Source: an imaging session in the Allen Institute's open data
# At the foot of layer 4, the screen shapes what running does, and gaze shifts which cells fire

Twice in this hour, the mouse was running when a new kind of stimulus began. On one occasion a screen full of drifting stripes gave way, after three seconds of grey, to a small patch of the same stripes, and the share of active cells in its visual cortex rose from 1.8% to 9.6%. On the other, plain grey gave way to a few flashing dots, and the share rose from 0.6% to 7.2%. Neither speed nor pupil size increased. Some of each jump was probably novelty, since the first dots briefly roused 6% of cells even in the still mouse. But later runs drew similar crowds. Running is often described as turning up the volume of visual cortex. In these cells it recruited a crowd for some pictures and almost no extra cells for others.

A second influence was easier to miss. The eye wandered over about 14 degrees, and its position changed which cells fired, even when the screen was blank. Once gaze was matched, responses half an hour apart were as alike as responses three minutes apart.

## The cells and what they saw

Layer 4 of primary visual cortex is the main target of the visual thalamus. Its small excitatory neurons pass the signal on within the cortex. Just beneath lie the larger pyramidal neurons of layer 5, which send output to distant targets. This recording, from the Allen Institute's V1 Deep Dive project, covers six planes between 338 and 418 micrometres deep. Depth and cell size suggest layer 4 and the top of layer 5.

Excitatory neurons carried the calcium indicator GCaMP6s and were imaged six times a second. Many appeared in several planes, and counting each once leaves about 1,280 cells. A cell is called active here when its fluorescence stands more than three times its noise above baseline.

The mouse, a 16-week-old male, was head-fixed on a disc and had no task. It saw drifting gratings, either full-screen or in a patch about 30 degrees wide. It also saw sparse bright and dark squares (the dots), flashed photographs, 30 showings of a 30-second film, and five minutes of grey.

The basic responses were conventional. Of all cells, 36% distinguished among the patch gratings and 33% among the full-screen ones. The dots revealed a receptive field in 34%, and 60% followed the film reliably. In all, 85% passed at least one of these tests, each set to admit 1% by chance. Every measurement below comes from this one session in one animal.

## Running recruits cells for some pictures only

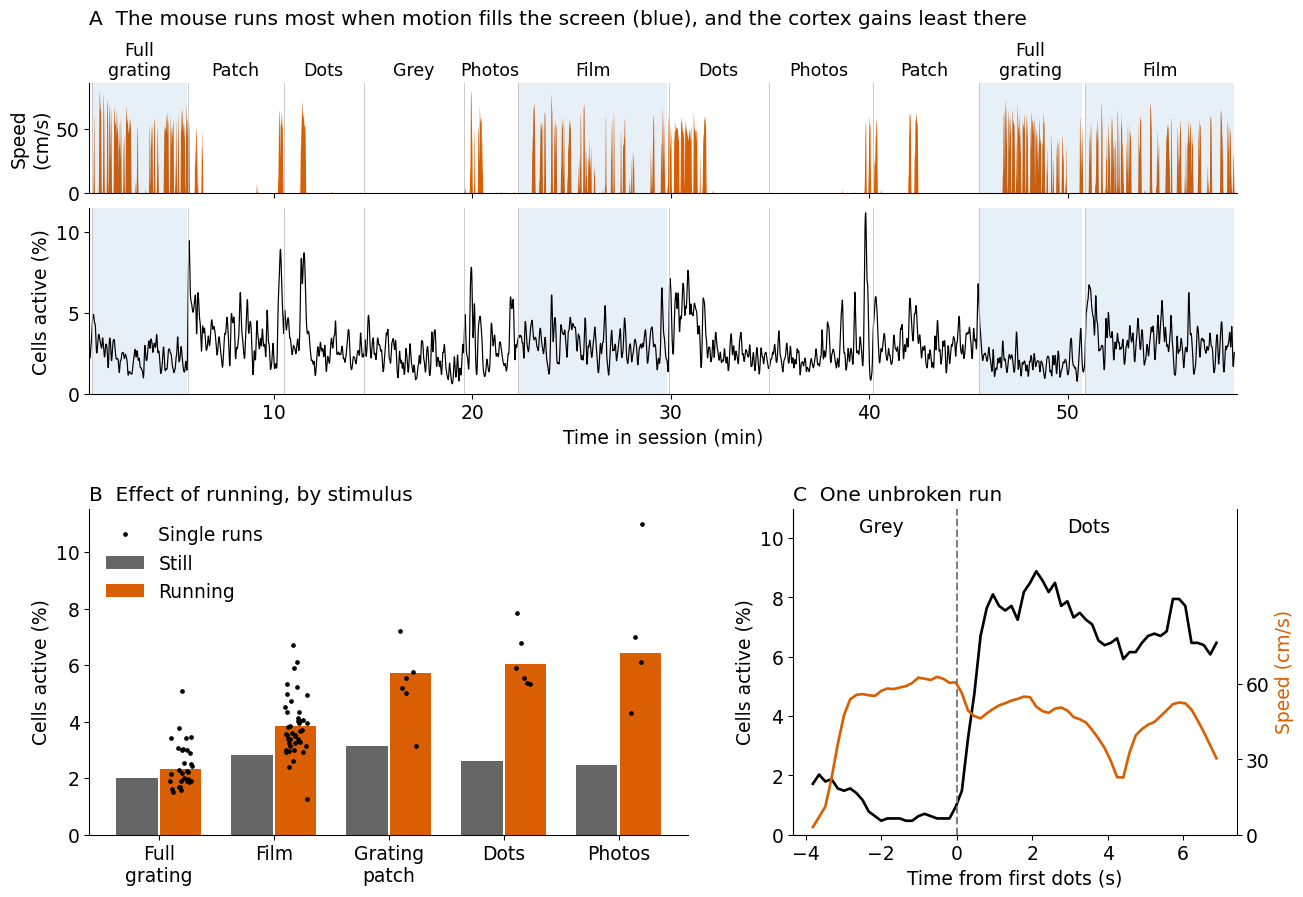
While the mouse stood still, 2 to 3% of cells were active on average, whatever was on the screen. Running pulled the stimuli apart. It raised the active share from 2.6% to 6.1% for dots, from 2.5% to 6.4% for photographs, and from 3.2% to 5.7% for the grating patch. For the film the rise was smaller, from 2.8% to 3.9%. For full-screen gratings it was from 2.0% to 2.3%, which could be chance. In the 11 seconds that the mouse ran facing a grey screen, only 1.6% of cells were active.

The running itself was much the same throughout, averaging 46 to 51 cm/s with a similarly wide pupil. The contrast between dots and full-screen gratings appeared in all six planes and remained when gaze was matched. Fresh runs after a rest did recruit more cells than repeated runs, but that does not close the gap. During repeated running, dots still engaged 5.7% of cells and full-screen gratings 2.1%. The large effects do rest on few occasions: six runs each for dots and patch, and four for photographs.

The cells were not indifferent to running during full-screen gratings. A tuned cell's response to its preferred grating nearly doubled, from an 11% to a 20% rise in fluorescence. The remaining cells were about 2% active in either state. With the patch, preferred responses grew by about 60%, and the remaining cells also went from 2.9% to 6.0% active. So running amplified a select few when stripes filled the screen, and drew in the wider population when the stripes were confined.

Other work offers a mechanism. Running increases the responses of somatostatin interneurons to large stimuli, and those of VIP interneurons, which inhibit them, to small stimuli (Dipoppa and colleagues, 2018). A large grating would then bring extra inhibition along with extra excitation, and only well-driven cells would benefit. No interneurons were recorded here, so this is an inference. Size also cannot be the whole rule, because the photographs were large too. My guess is that sustained, widespread motion holds inhibition up in a way that brief flashes do not.

## The cells that running lifts change with the stimulus

A cell boosted by running under one stimulus tended to be boosted again when that stimulus returned, 20 to 45 minutes later. Across cells, the two effects correlated at 0.49. Between different kinds of stimulus the correlation was only 0.20. Allowing for gaze lowered both figures, to 0.39 and 0.15, and kept the difference.

Very few cells reported locomotion as such. Only seven tracked speed over the session with a correlation above 0.3. For most, running probably multiplies whatever visual drive the cell is receiving, so that the stimulus chooses which cells gain. This agrees with the finding that excitatory cells respond little to locomotion in darkness (Pakan and colleagues, 2016). A cell labelled as running-modulated under one stimulus would often lose that label under another.

## A large grating holds cells back, then lets them rise

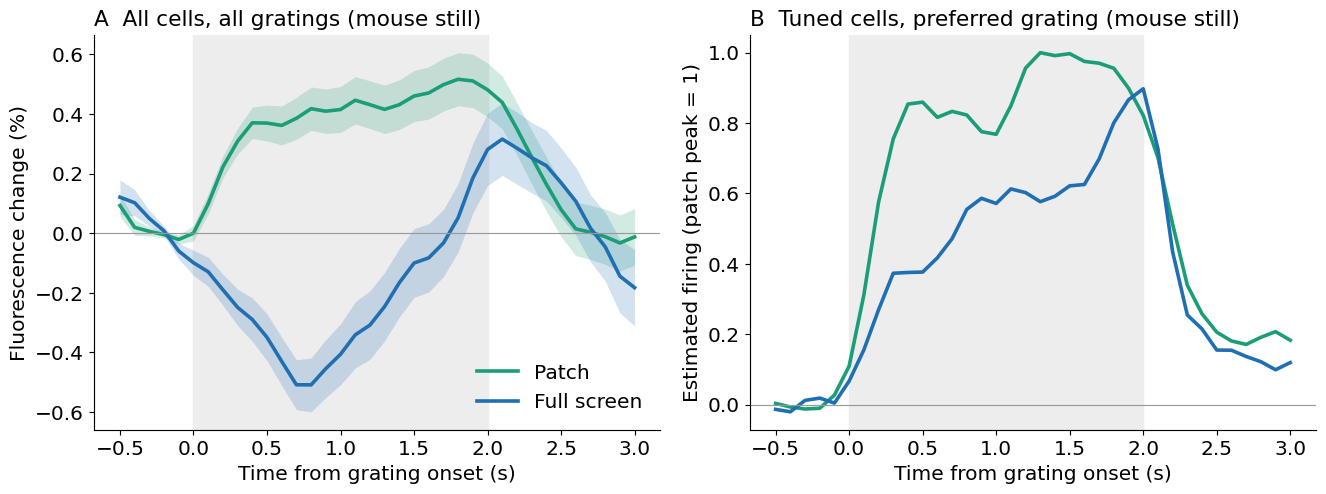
Surround suppression, the weakening of a response when a stimulus extends beyond the receptive field, was strong. About 90 cells were tuned to the patch and had receptive fields near its centre. In the still mouse they kept only 23% of their response when the same grating filled the screen. These cells were chosen for liking the patch. Across all cells with fields there, the best full-screen response was about 40% of the best patch response. Running weakened suppression in earlier work (Ayaz and colleagues, 2013). Here the patch-tuned cells kept 32% during running, but runs with the patch were too few to establish a difference.

The time course was less expected. In the still mouse, a patch raised the population's fluorescence within 0.4 seconds and held it there. A full-screen grating produced no net rise at first. Average fluorescence fell for 0.7 seconds and climbed above its starting level only as the two-second stimulus was ending. Some of that fall is the fading response to the previous grating, but the missing onset and the late climb appeared in both blocks.

Even cells shown their preferred full-screen grating started slowly. Their estimated firing in the last half-second was 2.0 times that early in the stimulus (95% interval 1.7 to 2.4). For the patch the ratio was 1.2. The sluggish indicator cannot explain the difference, because the 228 cells tuned to both sizes showed it too, with ratios of 2.1 and 1.3. Running hastened both responses, and the large grating still lagged. Full-screen fluorescence reached half its peak in 0.62 seconds during running, against 0.96 seconds at rest. For the patch the times were 0.45 and 0.65 seconds.

A plausible reading is that a large grating triggers strong inhibition at onset, which then tires. Cortical cells that grow more responsive during a steady stimulus are known, and have been linked to changing input from interneurons (Heintz and colleagues, 2022). Slowly building feedback from other areas could also produce the climb. Either way, the measured strength of suppression in these cells depends on when in the response one looks.

## The pictures also sway when the mouse runs

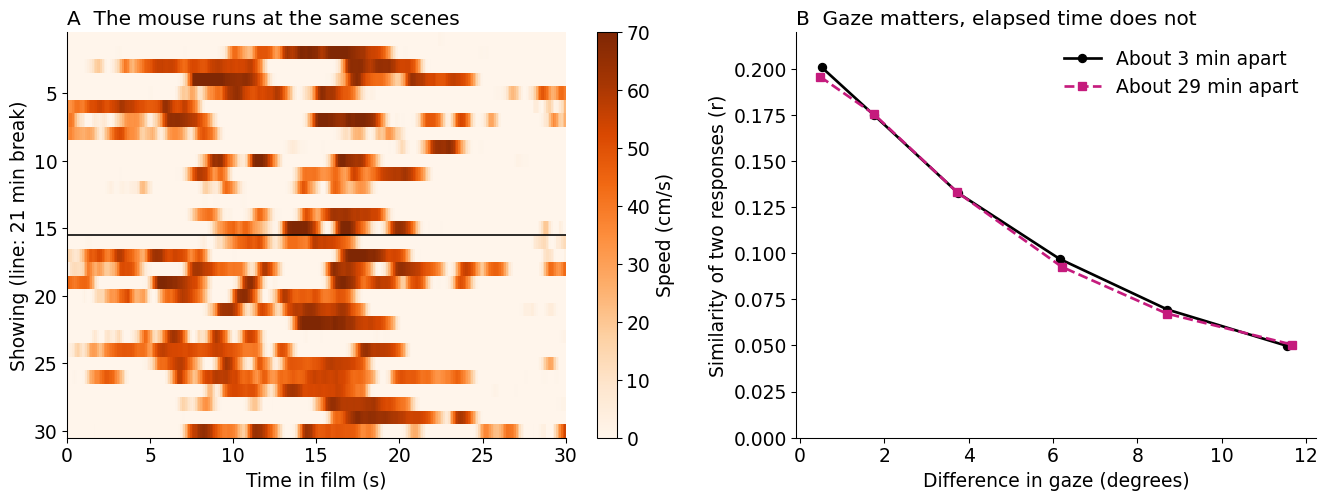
Behaviour was not independent of the screen. The mouse ran for 49% of the time during full-screen gratings and 38% during the film. It ran for 18% of the time with dots, mostly just after the film had ended, 10% with the patch, 7% with photographs, and never during the five minutes of grey. The contrast between the two grating sizes held when their order was reversed late in the session.

Within the film, running kept to a schedule. Seventeen seconds in, the mouse was running on 25 of the 30 showings. At 27.5 seconds it was running on none. The average speed profile of the first 15 showings matched that of the last 15 with a correlation of 0.93, across a 21-minute break. Time in the film accounted for 22% of the variation in speed, against 3% when the showings were shifted at random.

Nothing rewarded this. Large-scale visual motion may prompt locomotion, with particular scenes starting or stopping it, but the film itself was not available to check. Nor does the recording show that these cells cause the behaviour. It does show that a cell's average response to the film contains a repeatable dose of running, which averaging over more showings would never remove.

## Six degrees of gaze matter more than half an hour

Running came with a pupil 47% wider and a much busier eye. Rapid eye movements, typically about 6 degrees and nearly horizontal, occurred 18 times a minute around running and fewer than twice a minute at rest. Running also displaced the average gaze by about 4 degrees. Receptive fields moved across the screen with the eye, and that displacement supplies the scale in degrees used here.

These small shifts had large consequences (panel B above). When the same half-second of film was seen twice with gaze within 1 degree, the two patterns of activity across film-responsive cells correlated at 0.20. Single responses are noisy, so that value is the benchmark. With gaze about 6 degrees apart the correlation halved, to 0.095. At 10 to 15 degrees it was 0.05. A typical pair of showings differed by 4.5 degrees.

State mattered less. With gaze matched, similarity was 0.24 if the mouse ran both times, 0.19 if it was still both times, and 0.17 if it ran only once. Elapsed time hardly mattered at all. Over all gaze positions, showings about 3 minutes apart correlated at 0.124, and showings about 29 minutes apart at 0.121.

The likely cause is mostly optical: a moved eye puts a different piece of the scene on each small receptive field. Accordingly, the same range of gaze only modestly affected responses to full-screen gratings, which look alike everywhere (0.23 falling to 0.19). It strongly affected responses to the patch, which has edges (0.29 falling to 0.13).

Individual preferences were steady too. About 190 cells were clearly tuned in the first block of each grating size. When tested 35 to 45 minutes later, 91 to 92% kept their preferred orientation to within 30 degrees, where chance is 50%. Preferred direction held in 68 to 74%, where chance is 25%. Responses to films are known to drift over weeks (Marks and Goard, 2021), and changes in behaviour can pass for drift (Sadeh and Clopath, 2022). Over half an hour, this population showed no detectable drift in its film response.

## Some cells follow the eye even on a blank screen

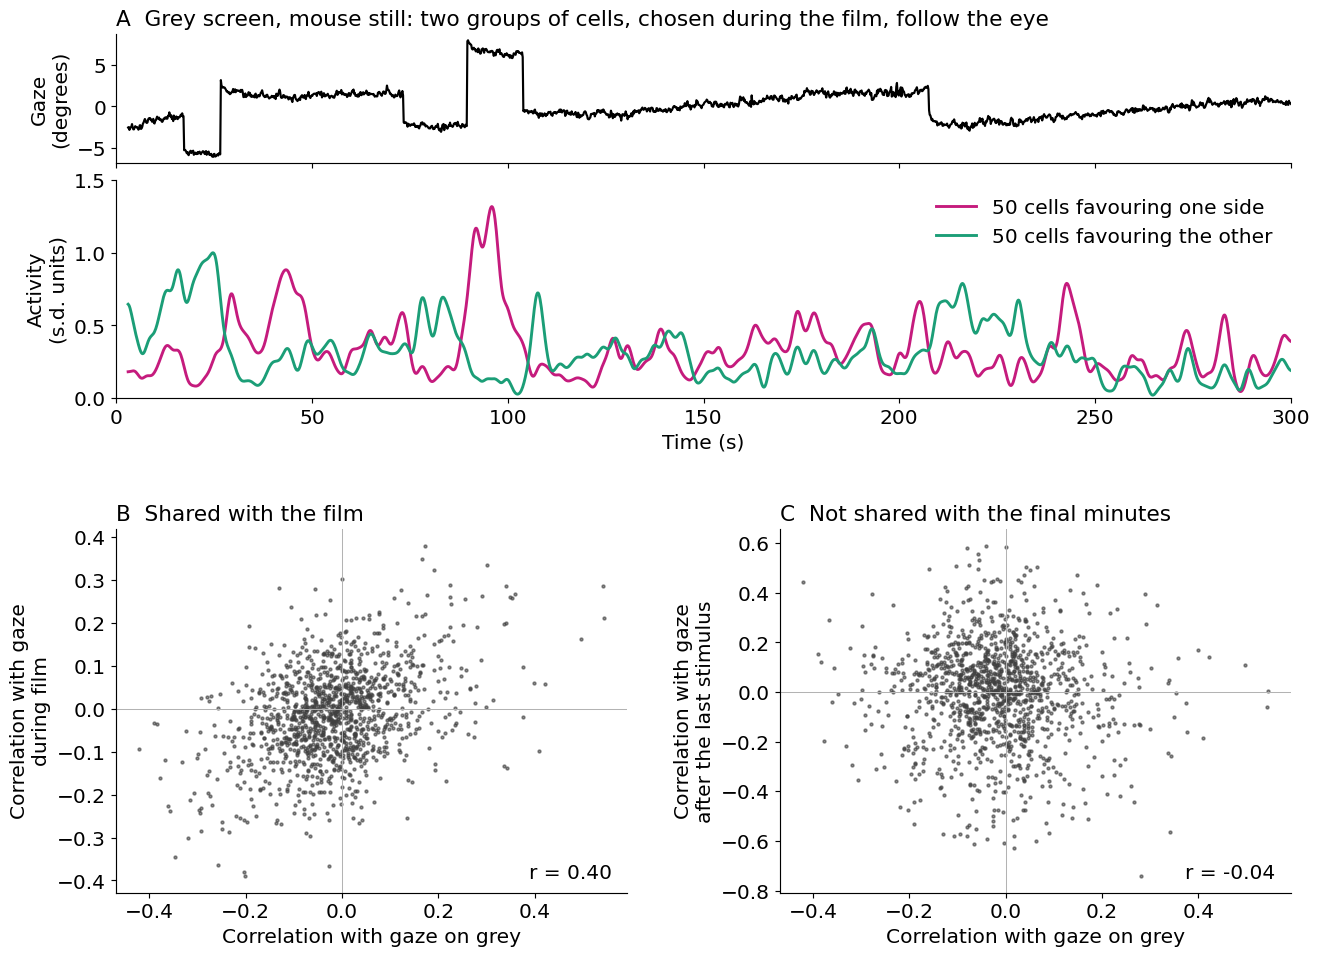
Sliding a uniform grey screen across the retina should change very little. Yet during the grey period, with the mouse still, 32 cells followed eye position with a correlation stronger than 0.3. Mismatching the eye record in time gave four such cells on average and never more than 21. Eighteen favoured one side and 14 the other.

The preference carried over between stimuli. Two groups of 50 cells, chosen only for favouring opposite gaze positions during the film, took turns on the grey screen as the eye moved. The difference between their activities tracked gaze with a correlation of 0.76. This was more than a burst after each eye movement, since it stayed at 0.72 with the first five seconds after every movement left out. The tissue around those cells showed little of it (0.19).

Across all cells, gaze preference on grey matched that during the film at 0.40, where mismatched records never exceeded 0.25. It matched that during full-screen gratings at 0.30 and during dots at 0.27. These values allow for running and pupil size.

It is tempting to conclude that the cells receive an internal signal of eye position, like the gaze-dependent gain known in primate cortex. The last six minutes of the recording argue for caution. The stimuli had ended and the pupil was 2.6 times as wide as on grey, so the display was probably much dimmer, though neither its content nor running was logged. About 170 cells now followed eye position, some staying active through fixations of more than 20 seconds. But their preferences were unrelated to those on grey (correlation −0.04). The two groups chosen during the film did still track gaze (0.63), though now the tissue around them did so too (0.59). A fixed internal signal acting alone should have preserved each cell's preference, and so should a mechanical shift of the brain with each eye movement.

Cells favouring opposite sides in those last minutes had receptive fields about 9 degrees apart, as if some stationary feature fell first on one set and then on the other. My guess is that vision also explains the grey-screen effect, through a reflection or uneven brightness present under every stimulus. An internal signal that acts together with visual drive remains possible. The grey period also held just six rapid eye movements. Whatever the source, part of the activity that would be called spontaneous depended on where the mouse was looking.

## Large cells and a few extremists

Ninety-nine cells had bodies more than about one and a half times the usual area. Of these, 88 lay in the three deeper planes, and they are probably layer 5 pyramidal neurons. They were active 6.2% of the time, against 2.4% for the small cells, and 84% followed the film reliably, against 56%. Clearer signals explain much of this. Among cells with comparably clear signals, the large ones were active roughly one and a half times as often, and the gap for the film narrowed to 85% against 71%. They may pool input from many sparsely firing neighbours.

Four cells, all in the two deepest planes, were specialists for the dots. One was active for 60% of the time that dots were shown, and almost continuously if the mouse was also running. It was active for 1.6% of the time during gratings and 0.3% during photographs. Bright squares at about six positions drove it. It behaves like a detector of small isolated objects, perhaps pooling over a wide area while being vetoed by any extended pattern.

Two other deep cells took opposite sides on arousal. One was active more than five times as often during running as at rest, yet was the cell most consistently suppressed by full-screen gratings. In the running mouse its signal sank through the gratings and rebounded in the grey gaps. The other was active for 30% of rest and 8% of running, and grew busier as the pupil narrowed. It was the most active cell of all on the grey screen. These are extremes picked from more than a thousand cells, and show the range of the population without establishing cell types.

## What this adds up to

These cells sit at or just below the point where vision enters the cortex, and their grating preferences held steady for the hour. Which of them fired at a given moment depended on the picture, the legs and the eye together. The picture influenced when the mouse ran. Running came with a shifted eye and amplified cells, and how many cells gained depended again on the picture. With imaging noise set aside, gaze and running accounted for a fifth to a third of the variation between showings of the film. That much of the circuit's apparent unreliability was a repeatable response to circumstances that the mouse itself kept changing.

